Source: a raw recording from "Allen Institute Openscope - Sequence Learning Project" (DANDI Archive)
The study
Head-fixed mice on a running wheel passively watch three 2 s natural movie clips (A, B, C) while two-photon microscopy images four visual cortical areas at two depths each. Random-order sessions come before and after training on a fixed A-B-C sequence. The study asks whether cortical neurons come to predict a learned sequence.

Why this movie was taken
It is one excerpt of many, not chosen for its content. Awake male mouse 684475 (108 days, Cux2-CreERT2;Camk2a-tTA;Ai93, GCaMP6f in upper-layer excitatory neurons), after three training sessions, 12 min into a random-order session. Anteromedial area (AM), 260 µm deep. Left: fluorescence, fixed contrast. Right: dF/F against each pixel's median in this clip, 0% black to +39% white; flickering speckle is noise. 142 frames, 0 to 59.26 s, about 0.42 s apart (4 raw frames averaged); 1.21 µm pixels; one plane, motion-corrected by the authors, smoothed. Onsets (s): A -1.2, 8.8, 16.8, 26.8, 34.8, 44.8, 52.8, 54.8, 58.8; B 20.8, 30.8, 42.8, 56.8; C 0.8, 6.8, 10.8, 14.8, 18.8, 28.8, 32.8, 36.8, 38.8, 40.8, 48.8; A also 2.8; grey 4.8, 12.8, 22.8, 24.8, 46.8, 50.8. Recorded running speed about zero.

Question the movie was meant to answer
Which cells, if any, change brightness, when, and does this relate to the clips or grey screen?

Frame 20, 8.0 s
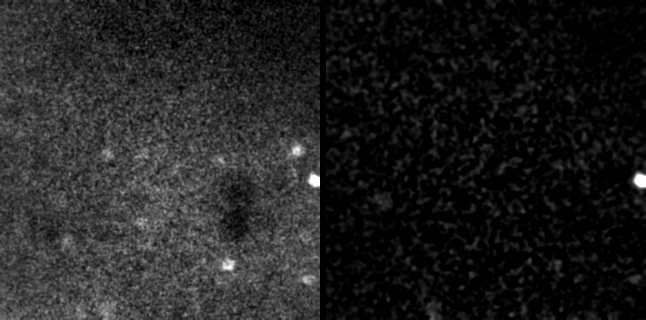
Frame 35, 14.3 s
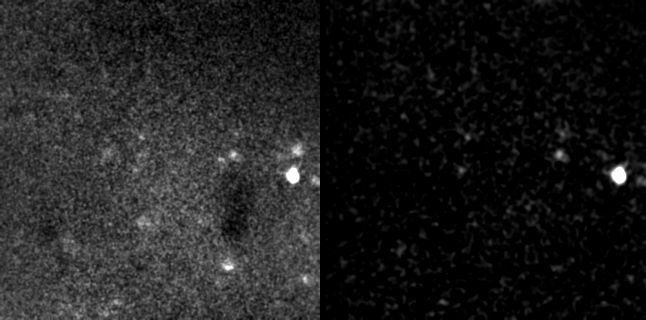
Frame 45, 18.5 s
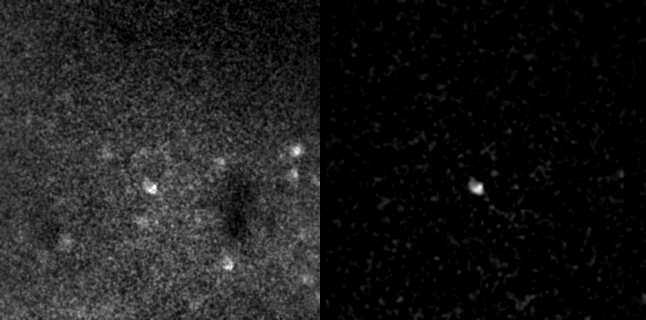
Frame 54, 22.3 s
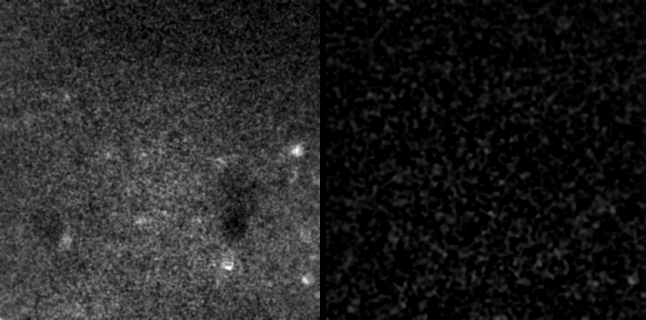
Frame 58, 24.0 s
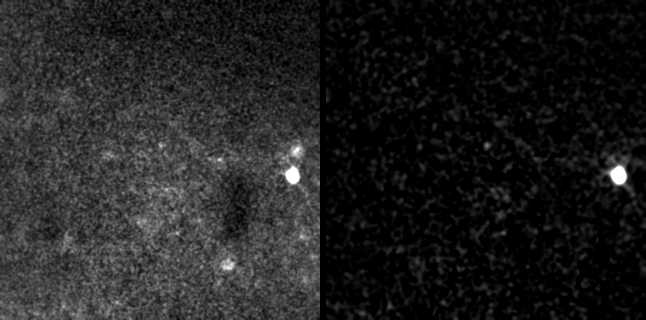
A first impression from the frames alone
One neuron repeatedly rises 0.8 to 1.2 s into clip C and not in A, B or grey. Seen: the same soma position brightens at 7.6, 11.8, 19.8, 37.8 and 49.6 s, each 0.8 to 1.0 s into C, with fainter rises in other C clips and clear failures at 0.8, 28.8 and 40.8 s. The summary gives p about 0.005 after allowing for cells and stimuli, and a similar response at this place a week earlier, before training. Inference: it encodes a scene or motion event inside C, with variable gain, rather than a learned prediction. It is the best-supported stimulus relation in the clip.

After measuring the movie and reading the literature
One neuron prefers a moment in one clip
One neuron in a mouse's higher visual cortex brightens about a second into one 2-second film clip on 8 or 9 of 11 showings, and a cell at the same place did so a week earlier, before recorded training, so an ordinary visual response explains it better than a learned prediction.

Not testable here: the full session, eye position, axial movement and clip content. What follows concerns one cell in one mouse.

A small soma at the far side of the field brightens about one second after clip C begins. With the surrounding ring subtracted, five of its seven clear maxima lie 0.77-1.03 s into C, at the first reader's frames, reaching 9-23% dF/F. By peak height, 8 of 11 C showings exceed all 18 A, B and grey showings; by window mean, 9 of 11 do. No circular shift gives as strong a lock. It survives correction over cells, stimuli and windows (p = 0.0002 by rank, 0.0054 by value) and over the field (p = 0.017).

Two maxima disagree: 8.83 s, as A begins, and 39.09 s, early in a C. The reader's 'not in A, B or grey' is nearly, not strictly, true.

The decisive support is the same mouse a week earlier, before recorded training. At the position predicted by vessels, without re-centring, 11 of 12 C window means exceed all non-C ones, and 1 of 961 grid positions is as C-locked. Against exclusivity, only 7 of 12 C peaks do, and 3 of 7 B clips show smaller rises. A day after the main movie the soma is not visible; a weak C rise at its place is not significant field-wide (p = 0.18).

The simplest reading is a visual response to something inside C, with variable gain. The lock is seen; its cause is inferred. A learned prediction is not needed: the response precedes recorded training, and no rise precedes the end of B, in only four B clips. An eye movement evoked by C remains possible.

Processing is unlikely to have made this. Projection is not involved, as each movie is one plane. Averaging four raw frames (0.42 s) blurs the delay but cannot choose C. The dF/F panel was not used for measurement. The lock remains without ring subtraction, and lateral shifts do not follow C; the ring itself is C-locked in the earlier movie, at about a tenth of the soma's size. The one-minute excerpt limits the count and could misstate reliability; it was not chosen for content (record).

The mean response was larger before training (12.2% against 7.1%), but running, depth and session time differ too, so no training effect is claimed.

The nearest known result is PMC8397750: brief V1 responses that keep their time in a movie for weeks while gain varies. Movie-fields are also known in AM-PM (PMC10619982). What is left is one AM example. Clip-locked cells were common in one other field, 11 of 26, and absent in two. No source paper was found.

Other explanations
1. Learned A-B-C prediction of C (about 3%): against - a C response existed before recorded training; no rise late in B afterwards (4 of 4 B clips between -1.7 and 0.3%), though 4 clips is few; C after A, grey or B can evoke it. Only one C followed B in the main movie.
2. Chance pick among cells and stimuli (under 1%): corrected p 0.0002-0.017, and a separate movie repeats place, clip and delay.
3. Neuropil or brain movement (about 2%): the lock survives without subtraction and shifts do not follow C. Against my reading: in rec_16014920 the ring alone is C-locked (+1.2%, p = 0.0018) and in rec_16015000 marginally (+0.6%, p = 0.036); the ring effect in rec_16014920 is about a tenth of the soma's +13.4%. Axial movement was not measured.
4. Eye movement, pupil or arousal evoked by C (about 8%): cannot be tested here. Locking mainly in one soma in the main field argues against a global cause, but not against an eye movement shifting this cell's receptive field.
5. Different C-tuned cells on the two days (about 5-10%, affects only the cell match): depth 260 against 275 um.
6. Lower gain after training has several confounded causes: running mostly 22-37 cm/s against none, depth, session time, drift, training. Mean differs (Mann-Whitney p = 0.015); spread does not clearly (Levene p = 0.29 raw, 0.049 normalised).

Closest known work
NEAREST: PMC8397750 (opened in passages; Xia 2021). Same - mouse L2/3 neurons respond to repeated natural movie clips in brief episodes precise in time across weeks, with gain varying by trial and week. Differs - V1, GCaMP6s, a 30 s movie, no clip randomisation or sequence training. Left as new: only this one AM cell as an example.
PMC10619982 (opened in passages): 97% of LGN, V1 and AM-PM neurons have movie-fields, and tuning holds in immobile mice. Differs - firing rates in another movie; no week-apart cell match in the passages read.
PMC8397766 (opened in passages): V1 movie responses drift over weeks, gaining and losing peaks; pupil-gain correlation moderate.
PMC8967903 (opened in passages): running raises single-neuron reliability (computed with gratings) in areas including AM.
PMC10849505 (opened in passages): V1 grating-type sequence learning with raised activity at omitted stimuli; a different effect.

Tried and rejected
My first draft said 12 of 12 before training and no comparable B response; the same peak measure on non-C clips did not support that wording, so both are narrowed. Anticipation late in B: none in 4 clips. Dependence on the preceding clip: C after grey looks larger (7.1, 12.6, 19.7%) than after A (-0.4 to 10.8%), n = 3 against 5 and overlapping, not claimed. Within-clip drift in gain: Spearman 0.20, p = 0.56. Off-window events as a C-offset rebound: two cases only. Locking of cells elsewhere to a clip or grey (family-wise p < 0.05): main 1 of 15, rec_16014920 3 of 24, rec_16015000 2 of 3, rec_16015592 0 of 25, rec_16015188 0 of 42, rec_16014910 11 of 26. It is thus common in one field and absent by this test in two. A first registration script failed on a library argument and was rewritten.

